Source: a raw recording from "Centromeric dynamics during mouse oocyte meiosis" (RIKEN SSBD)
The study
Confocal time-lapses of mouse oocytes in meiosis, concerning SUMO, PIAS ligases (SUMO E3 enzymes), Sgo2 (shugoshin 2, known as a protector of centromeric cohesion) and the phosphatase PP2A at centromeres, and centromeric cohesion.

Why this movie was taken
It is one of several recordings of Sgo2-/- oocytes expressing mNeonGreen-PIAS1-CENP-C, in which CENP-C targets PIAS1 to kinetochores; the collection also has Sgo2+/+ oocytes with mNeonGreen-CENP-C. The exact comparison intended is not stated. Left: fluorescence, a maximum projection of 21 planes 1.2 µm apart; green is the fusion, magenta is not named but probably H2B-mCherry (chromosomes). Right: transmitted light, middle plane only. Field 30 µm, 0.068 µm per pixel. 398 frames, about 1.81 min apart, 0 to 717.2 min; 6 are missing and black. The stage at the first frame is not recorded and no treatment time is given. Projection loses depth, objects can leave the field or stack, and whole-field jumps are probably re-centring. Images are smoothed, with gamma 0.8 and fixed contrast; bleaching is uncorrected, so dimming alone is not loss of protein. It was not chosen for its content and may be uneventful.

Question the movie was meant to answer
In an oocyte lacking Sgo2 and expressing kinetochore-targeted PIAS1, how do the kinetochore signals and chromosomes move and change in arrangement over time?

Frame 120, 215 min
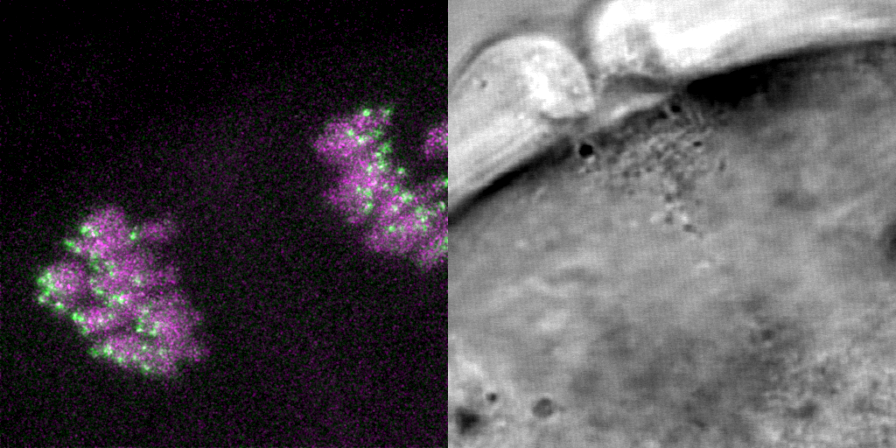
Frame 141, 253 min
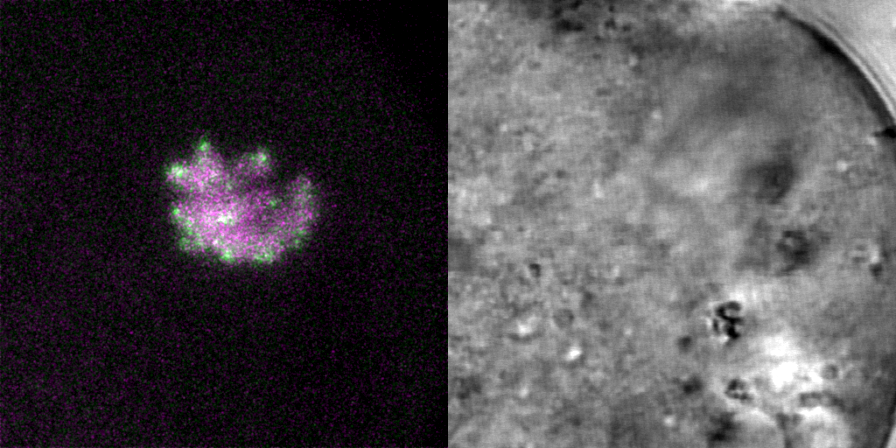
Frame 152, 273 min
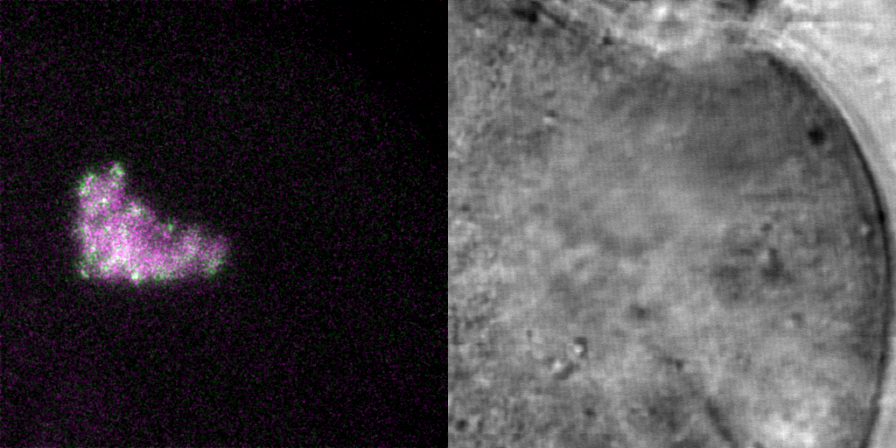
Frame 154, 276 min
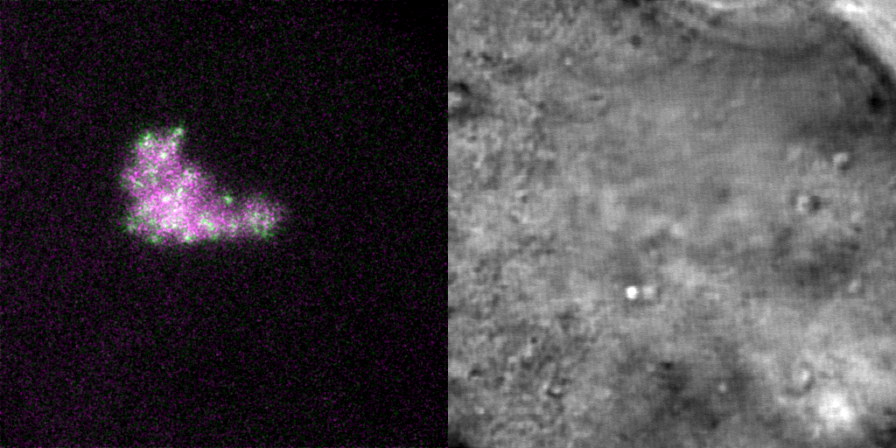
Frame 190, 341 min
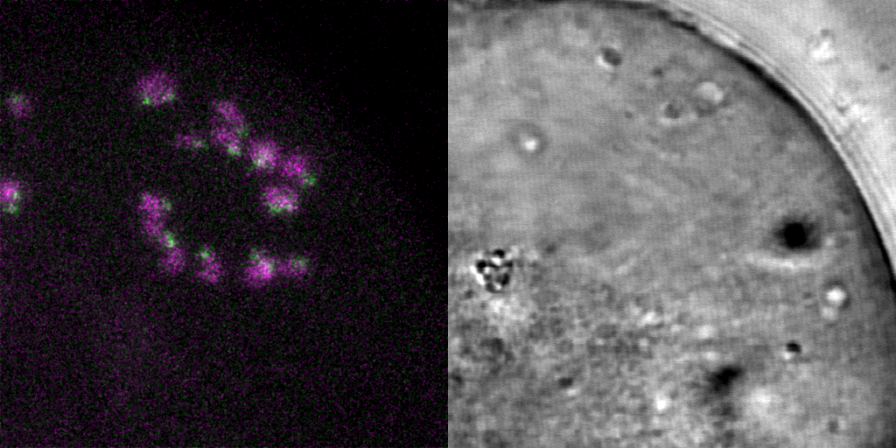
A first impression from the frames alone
PIAS1-CENP-C appears to spread over chromatin from anaphase I and withdraw to foci as the set disperses. Frames: until 204 min the fusion is in sharp foci and the chromatin between them carries little of it. At 215 to 224 min the foci look blurrier and the chromatin as a whole carries more fusion signal. This persists on the compact set from 246 to 285 min. At 307 min the chromatin between foci is again nearly free of it. Bleaching alone would not produce a rise followed by a fall. Established: many chromatin proteins rebind when Cdk1 activity falls, and PIAS proteins have a DNA-binding SAP domain. Inference: the spread may report the low-Cdk1 window between meiosis I and II, so its end, close to dispersal, would mark meiosis II entry. It could also mean that tethered PIAS1 reaches chromosome arms. The notes do not mention it. Main doubt: many foci crowd in projection, and the ratio to chromatin label could shift with depth or bleaching.

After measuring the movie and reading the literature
Kinetochore protein coats whole chromosomes between meiotic divisions
In all five filmed mouse eggs that reached the first meiotic division, a fluorescent CENP-C kinetochore protein (four with PIAS1 attached, one without) spread over whole chromosomes; in the four that stayed in view it came off again after about 70-80 minutes.

The cause is not tested here: that would need endogenous CENP-C staining, a Cdk1 sensor and CENP-C mutants, none of which is available. Raw planes were also unavailable, so all measurements are on maximum projections.

What is seen is clear. At metaphase I the fusion sits in sharp kinetochore dots. Within one or two frames of homologue separation it also coats the chromosomes, stays over an hour on the compact set, and then leaves. In the main movie the off-focus green/red ratio went 0.241, 0.630, 0.603 and 0.297; half-rise to half-fall took about 74 min. The rise occurred in 5 of 5 oocytes that reached anaphase I, and the fall in 4 of 4 that stayed in view; a movie without anaphase showed neither.

Could projection, crowding or display scaling make it? At matched chromatin brightness, green in the main movie goes 26, 60, 60 and 30, with or without gamma correction the pattern holds, and a stricter distance leaves it. A model of broad halos around foci still needs the chromatin term to almost triple. Separated anaphase arms are visibly painted. Crowding may add some signal in the tightest sets, and beyond 1.4 µm the main movie showed no rise in the few pixels available.

The PIAS1 reading is not needed. A Sgo2+/+ oocyte with mNeonGreen-CENP-C alone shows the same rise and fall (0.125, 0.448, 0.148) over about 80 min, against 74, 78 and 69 min with PIAS1. This is one informative control from another session, so a PIAS1 contribution remains possible.

The low-Cdk1 window fits: published cyclin B1 is lowest about 10 min after anaphase I onset. It is inferred, since phosphatase activation and separase act at the same time. Whether withdrawal comes before scattering is also unsettled. In the control it was partly complete on a compact set, but that set is probably in the polar body; in the main movie and L4 the two coincide, and in L8 spreading had begun. After withdrawal kinetochore peaks are dimmer in the three PIAS1 movies followed, which bleaching could explain.

The nearest opened paper uses the same probe in the same cell (PMC13679647); the passages read do not mention arm signal, and its videos were not viewed. Left as new is the transient coating. Rebinding to chromatin at division exit is a known kind of event (BAF, abstract only). The probable source paper (Ding et al. 2018) could not be read. Because the fusion is exogenous, this may show the weak affinity of excess CENP-C. One practical point stands: in these 4 oocytes PIAS1 tethered through CENP-C was not confined to kinetochores after anaphase I, the period the study concerns.

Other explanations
1. PIAS1/SAP binding as the main cause, about 7%: unnecessary in the one informative control. An added PIAS1 contribution is untested, since contrast and session differ; fold change was 3.6 in the control and 2.3-2.6 in the three PIAS1 movies with full windows.
2. Crowding or projection, about 3%: persists at matched red, stricter distance and in the halo model; visible on separated arms. It may add some signal in tight sets. Against my reading: on the still compact control set at frames 184-189, green at matched red is 28, below 53-59 in the window but above 16-18 before and after, so withdrawal there was partial before scattering.
3. Bleaching, bleed-through, contrast, saturation, about 2%: red does not follow; onset follows anaphase (half-rise frames 97, 100, 120, 128, 137), not clock time.
4. Redistribution from foci: not supported; peaks do not collapse during the spread. They rose in L4 (81 to 114) and L8 (80 to 155), partly from added arm haze, and fell slightly in the main movie and control (100 to 86-90).
5. Sgo2-loss phenotype: not needed, present in 1 Sgo2+/+ oocyte.
6. Overexpression exposing weak general chromatin affinity: untested and compatible, likely part of the cause.
7. The mNeonGreen tag binding chromatin: untested, unlikely.

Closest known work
Nearest opened: PMC13679647 (passages read), mNeonGreen-CENP-C mRNA in mouse oocytes filmed from GVBD to metaphase II. Same probe and stages; passages report kinetochore localisation, no post-anaphase arm signal. Its videos were not viewed and may show it. Left as new: the transient whole-chromosome coating and its timing.
- PMC10721191 (passages read): Drosophila oocytes, CENP-C on non-centromeric chromatin after CID overexpression; different cause, and metaphase I.
- PMC6168559 (passages read): cyclin B1/Cdk1 timing at anaphase I; no CENP-C arm data seen.
- PMC12436617 (passages read): proposal that Cdk1 only partly recedes between divisions; cites Ding 2018.
- PMC7438335 (not opened, abstract): BAF leaves chromatin when phosphorylated and returns at mitotic exit; same kind of switch, other protein.
- A remembered CDK1/CENP-C phosphorylation paper was not found or openable; a lead only.

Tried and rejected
- PIAS1 as necessary: against it, 1 of 1 informative control.
- Crowding and display scaling: halo model, distance bins, matched red, gamma kept, stricter exclusion.
- Bleaching, bleed-through, saturation.
- Claim that withdrawal precedes scattering: kept only for the control, and only partly. Its half-fall is at 181 with scattering from about 190. In the main movie (161 against 160-164) and L4 (143 against about 142-146) they coincide; in L8 spreading has begun (by 134) at half-fall (135).
- The control set followed at 142-190 lies in the small round cell, probably the polar body, so its fall is not direct evidence about the egg; both sets are low at 194-204.
- Beyond 1.4 µm: no rise in the main movie at 118-121 and no usable value later; uninformative or against.
- The automatic half-fall for L5 (frame 204) is meaningless, as chromosomes were out of view.

